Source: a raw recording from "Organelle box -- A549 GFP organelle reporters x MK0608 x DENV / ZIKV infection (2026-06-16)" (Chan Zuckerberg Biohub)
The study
Live A549 human lung adenocarcinoma cells, each well carrying one GFP organelle marker and one mCherry virus reporter, are filmed with or without dengue or Zika virus, and with the antiviral MK-0608 (a chemical inhibitor of viral genome replication) or its solvent DMSO.

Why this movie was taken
It is one field of well D5, given Zika virus and 30 µM MK-0608, in a collection comparing drug and infection arms; other wells are Zika with DMSO, uninfected with MK-0608 and uninfected with DMSO. Top left: GFP-TOMM20, mitochondrial outer membrane (maximum projection, perhaps not the cells' whole depth). Top right: label-free phase, one plane. Bottom left: mCherry pAL17, a Zika translocation sensor; from general knowledge, such sensors are anchored in the endoplasmic reticulum and move into the nucleus once the viral protease cuts them. Bottom right: merge, GFP green, mCherry magenta. Spinning-disk confocal, 0.353 µm per pixel; four frames, at 0, 6, 12 and 18 h after the first, which was a few hours after virus was added (dose not given). Cells can move, divide or detach unseen between frames. Gamma is 0.7, bright parts can saturate, and bleaching, drift and focus are uncorrected.

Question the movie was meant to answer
In cells given Zika virus and MK-0608, where is the sensor signal, what do the mitochondria look like, and does either change over 18 h?

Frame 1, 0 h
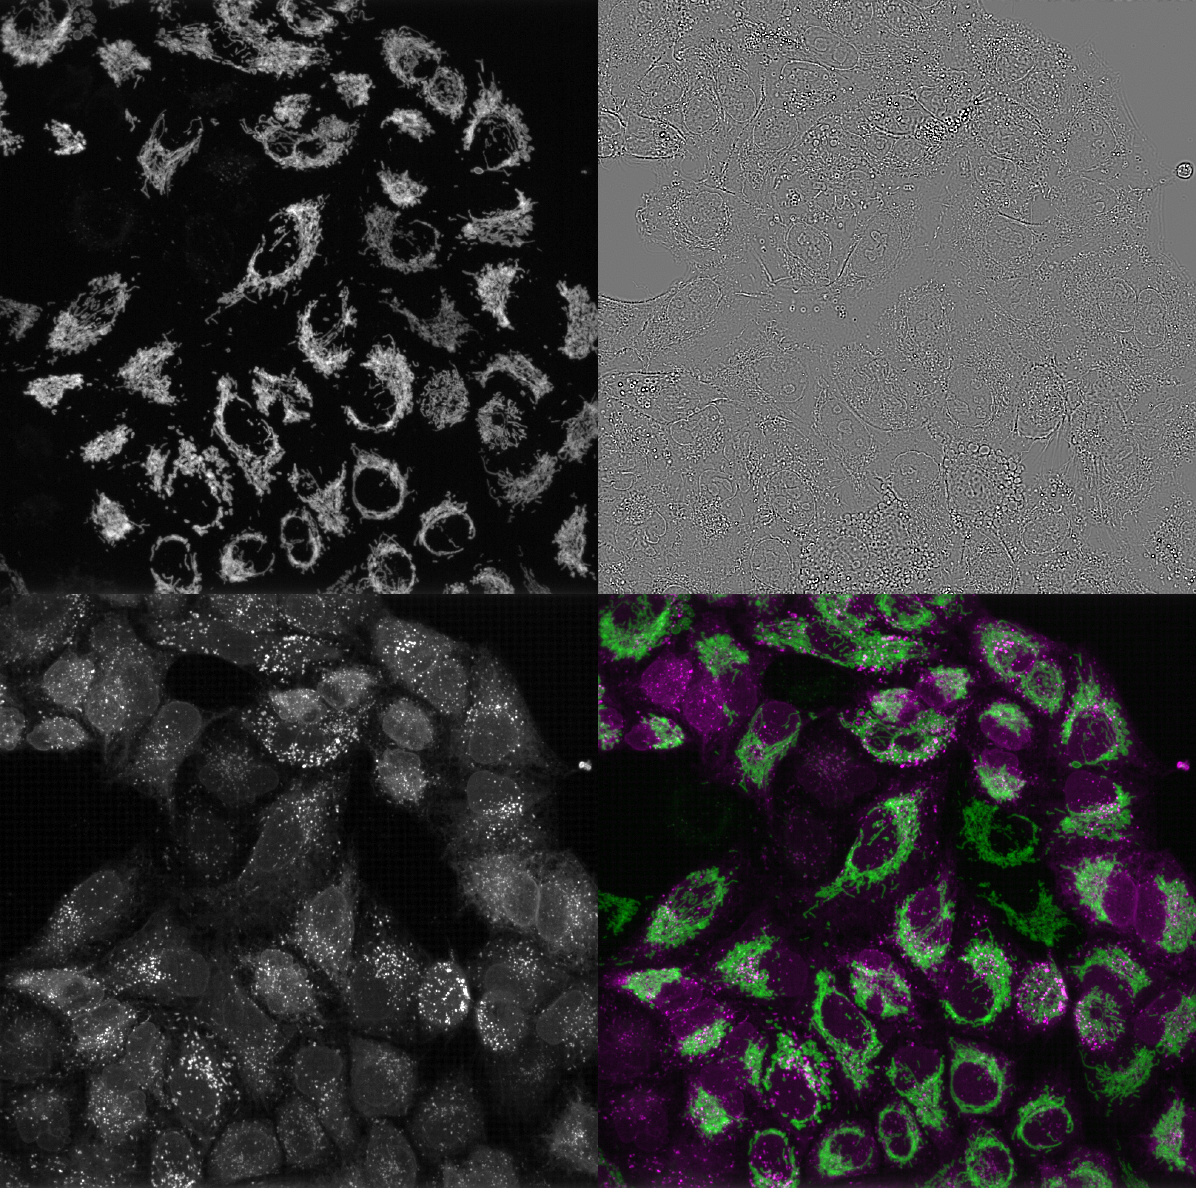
These A549 cells pair a mitochondrial marker with a reporter of viral protease. Zika's RNA genome is translated at the endoplasmic reticulum (ER) into a polyprotein that the viral NS2B-NS3 protease helps cut; the same protease should release the ER-anchored sensor, letting mCherry enter the nucleus. MK-0608, known as a nucleoside analogue, blocks genome copying rather than entry or the first round of translation, so protease should stay scarce if it works. The movie tests whether the sensor stays out of the nucleus and the mitochondria keep their form.

A few hours after virus addition, most cells look healthy, spread and in contact. GFP-TOMM20 outlines dense, mostly tubular mitochondria gathered beside or around the nucleus, with threads reaching outward. One cell in the lower left of the sheet has short, thick mitochondria, so some fragmentation is already present, and a few cells barely express the marker.

The sensor forms a diffuse haze with bright cytoplasmic puncta, probably lysosomes or aggregates holding mCherry. Several nuclei show a smooth signal equal to or slightly above the surrounding cytoplasm. This may be uncleaved or leaked reporter, signal from above or below the nucleus, or early cleavage; one time point cannot separate these, so it serves as the baseline.

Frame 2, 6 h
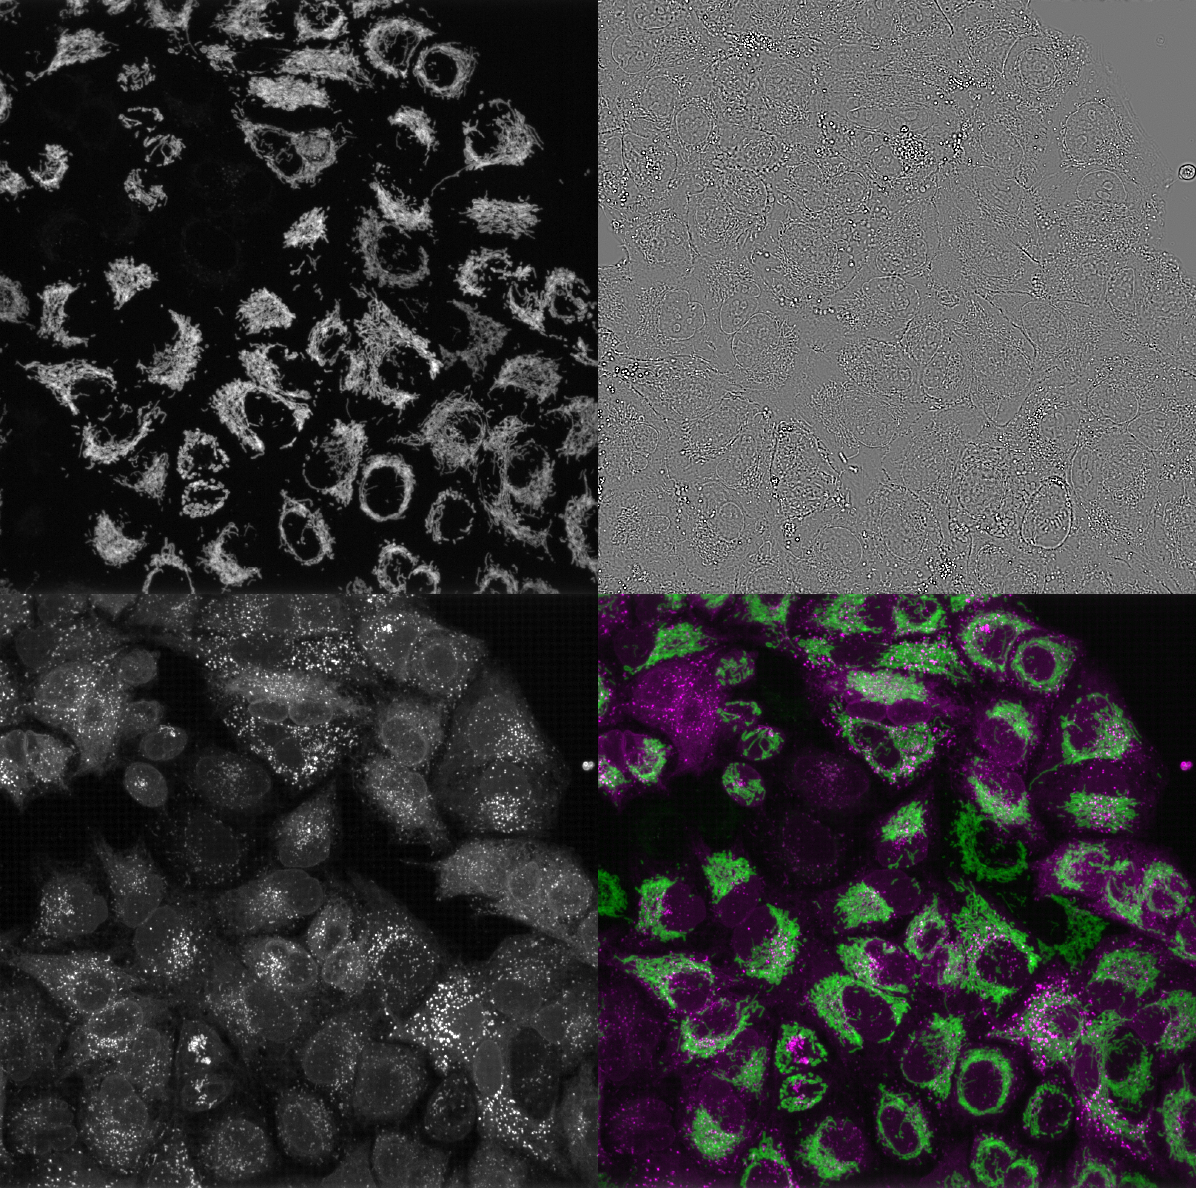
The monolayer stays alive and motile, with no wave of protease activity visible: the cells have rearranged and partly filled the gap at the left margin, while most nuclei still carry sensor haze close to the cytoplasmic level, much as at baseline. A few small cells show smooth nuclear signal, too ambiguous to call cleavage. This says little about MK-0608 yet: a Zika field given only DMSO also has almost no filled nuclei at this stage, so viral protease is probably still too scarce to register with or without the drug.

Most mitochondria remain long threads around or beside the nucleus. The exception is a close pair of small cells near where the fragmented cell lay, each with a ring of short mitochondria and one holding most of the bright sensor clumps. They are probably its daughters: cells fragment mitochondria during mitosis to share them out. Because that cell was already fragmented and spread at 0 h, stress remains possible. Small neighbouring cells in the upper left, with sparse mitochondria, may also be recent daughters. Sensor puncta have gathered beside some nuclei, suggesting lysosomal turnover rather than translocation.

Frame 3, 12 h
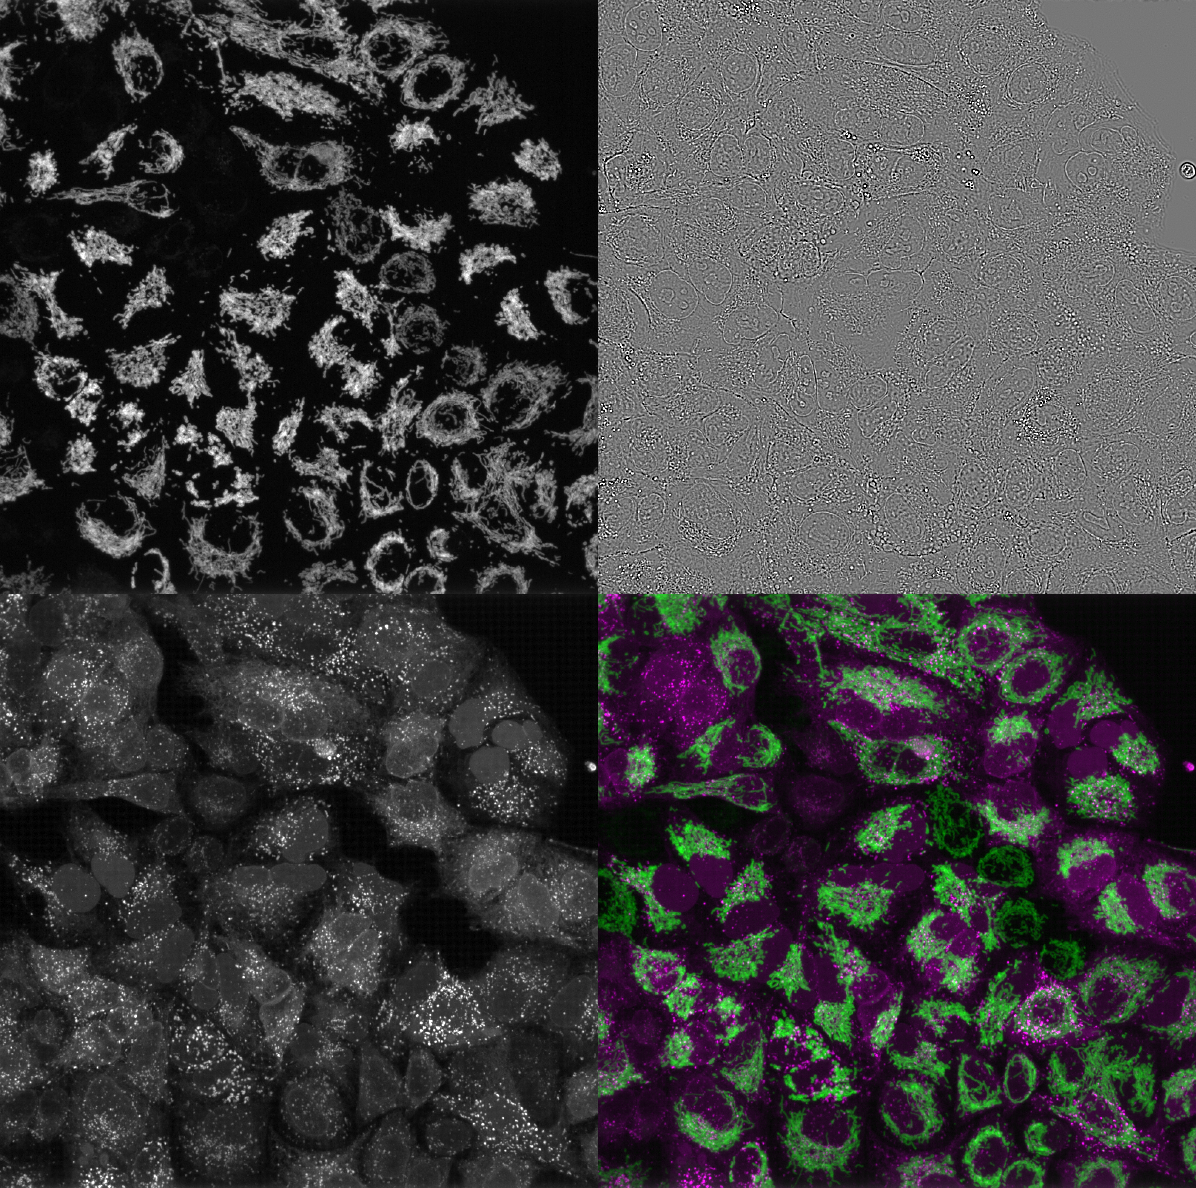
Viral protease has probably become active in a minority of cells. Smooth nuclei, brighter than much of their cytoplasm and without the earlier rim of envelope signal, appear near the upper right edge of the sheet, at mid-left and in the centre; in the upper right cells nuclear signal is about one and a half times its 6 h level. Cleaved sensor entering the nucleus would do this. Uninfected fields, with or without MK-0608, show no such nuclei, so leakage and cell thickness are weak explanations. A Zika field given DMSO already has many more, and brighter, filled nuclei at this time, so MK-0608 probably delays Zika without silencing it.

Mitochondria in several of these cells form compact clumps beside the nucleus. Some were clumped like this at 6 h, and uninfected cells show such clumps too, so this is not yet an infection effect. Many neighbours keep tubular networks.

The sheet still grows. One upper right cell has probably divided, since its place now holds two nuclear groups with separate mitochondrial clumps and already smooth nuclei. Two sensor-poor cells with dim GFP-TOMM20 have become a column of four, probably also by division. Where the small pair lay, two adjoining cells with strongly fragmented mitochondria and many sensor puncta persist. If they are the same daughters, my mitotic explanation weakens, since fragments usually re-fuse soon after division, and chronic stress becomes likelier.

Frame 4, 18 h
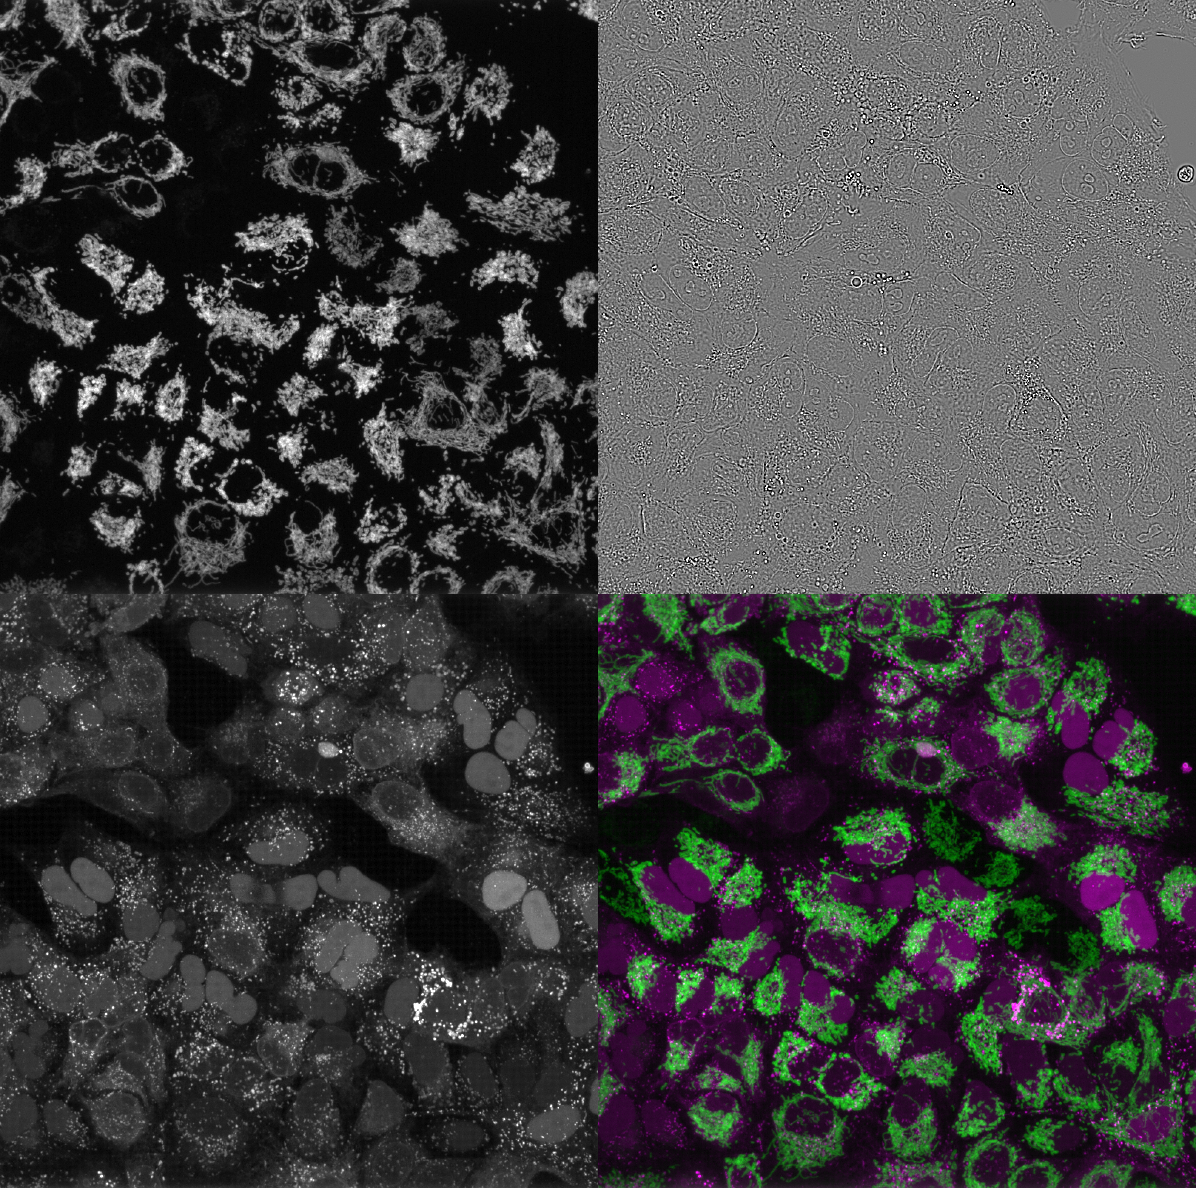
Viral protease now appears active in many cells. Sensor fills about two dozen or more nuclei smoothly, often two to four times above the surrounding cytoplasm. In the pair at the right, where nuclei barely differed from cytoplasm at 12 h, nuclear signal has about doubled while the cytoplasm has fallen to about half or less, as expected if ER-anchored sensor is cut and moves into the nucleus. Uninfected fields, with or without MK-0608, still lack such nuclei, so leakage or a drug effect is unlikely. A Zika field given DMSO looked like this 6 h earlier and now has still brighter nuclei, suggesting that MK-0608 delayed viral protein by several hours without preventing it.

Several filled nuclei are notched or lobed. A viral compartment built from ER may press on them, though some nuclei are lobed without virus.

In many of these cells the mitochondria lie packed beside the nucleus, somewhat shorter and rounder than in cells that keep long threads, including the one with the densest sensor clumps. In A549 cells infected with the related West Nile virus, mitochondria condense around the viral compartment late in infection [PMC13288479]. Here the link is loose: similar clumps were present at 0 h and occur in uninfected wells, the sensor-poor column has also become more compact, and strongly fragmented mitochondria persist near the original fragmented cell without clear nuclear sensor. The sheet shows no widespread detachment.

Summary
After Zika enters an A549 cell, its genome is translated at the ER. The viral protease should then cut the ER-anchored sensor and let mCherry enter the nucleus. MK-0608 should limit this by blocking genome copying. At 0 h and 6 h the sensor lay mainly as cytoplasmic haze and puncta, with ambiguous faint signal in some nuclei, and most cells had tubular mitochondria, often gathered to one side of the nucleus. By 12 h a minority of cells, near the upper right edge, at mid-left and in the centre, had smooth nuclei brighter than much of their cytoplasm. By 18 h about two dozen or more nuclei were filled and the cytoplasm around several had dimmed, as expected if sensor moved from ER to nucleus. Uninfected fields, with or without MK-0608, never showed this, whereas a Zika field given DMSO reached a similar state by 12 h with brighter nuclei by 18 h. Protease therefore probably accumulated despite the drug, but several hours later. In many of these cells mitochondria were packed beside the nucleus, with some short pieces, while other cells kept long threads; uninfected cells show such packing too. The cells rearranged, some probably divided, and the sheet showed no widespread detachment.

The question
Largely answered for the sensor, less so for mitochondria. The sensor is mainly cytoplasmic at 0 h and 6 h, becomes nuclear in a minority of cells at 12 h and is clearly nuclear in many at 18 h, though not in all; a second field of the same well behaves alike. The uninfected fields make leakage or a drug effect unlikely, and the DMSO comparison suggests a delay of roughly 6 h, from one vehicle field and one well per arm, so its size is uncertain. Mitochondria start mostly tubular and perinuclear. By 18 h many form compact clumps with short pieces, but the change is modest, overlaps with cells lacking bright nuclei and is not specific to infection. Replicate wells, measured nuclear-to-cytoplasmic ratios and single-cell mitochondrial measurements would settle both.

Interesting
1. Bright nuclei at 18 h often lie in touching pairs or small groups. Some are probably single nuclei notched or lobed, perhaps pressed by a viral compartment beside them; deep lobes are conspicuous in the Zika field given DMSO, though milder ones occur without virus. Others may be sisters: one upper right cell probably divided between 6 h and 12 h, and its group filled together. Local spread is also possible. Frequent imaging with DNA and membrane dyes would separate these, and neutralising antibody would test spread.

2. One upper-central cell appears to hold two nuclei throughout, and from 12 h a compact sensor-bright body lies beside them. This could be a micronucleus, a swollen lysosome or engulfed material. I am moderately sure of the two nuclei and unsure of the body; DNA and LAMP1 staining would test it.

3. The cell with the densest sensor clumps kept long mitochondria and no bright nucleus at 18 h. It may be uninfected, or its sensor may be trapped in lysosomes and unavailable to protease, giving a false negative. This is speculative; NS3 or double-stranded RNA staining with a lysosomal marker would decide.

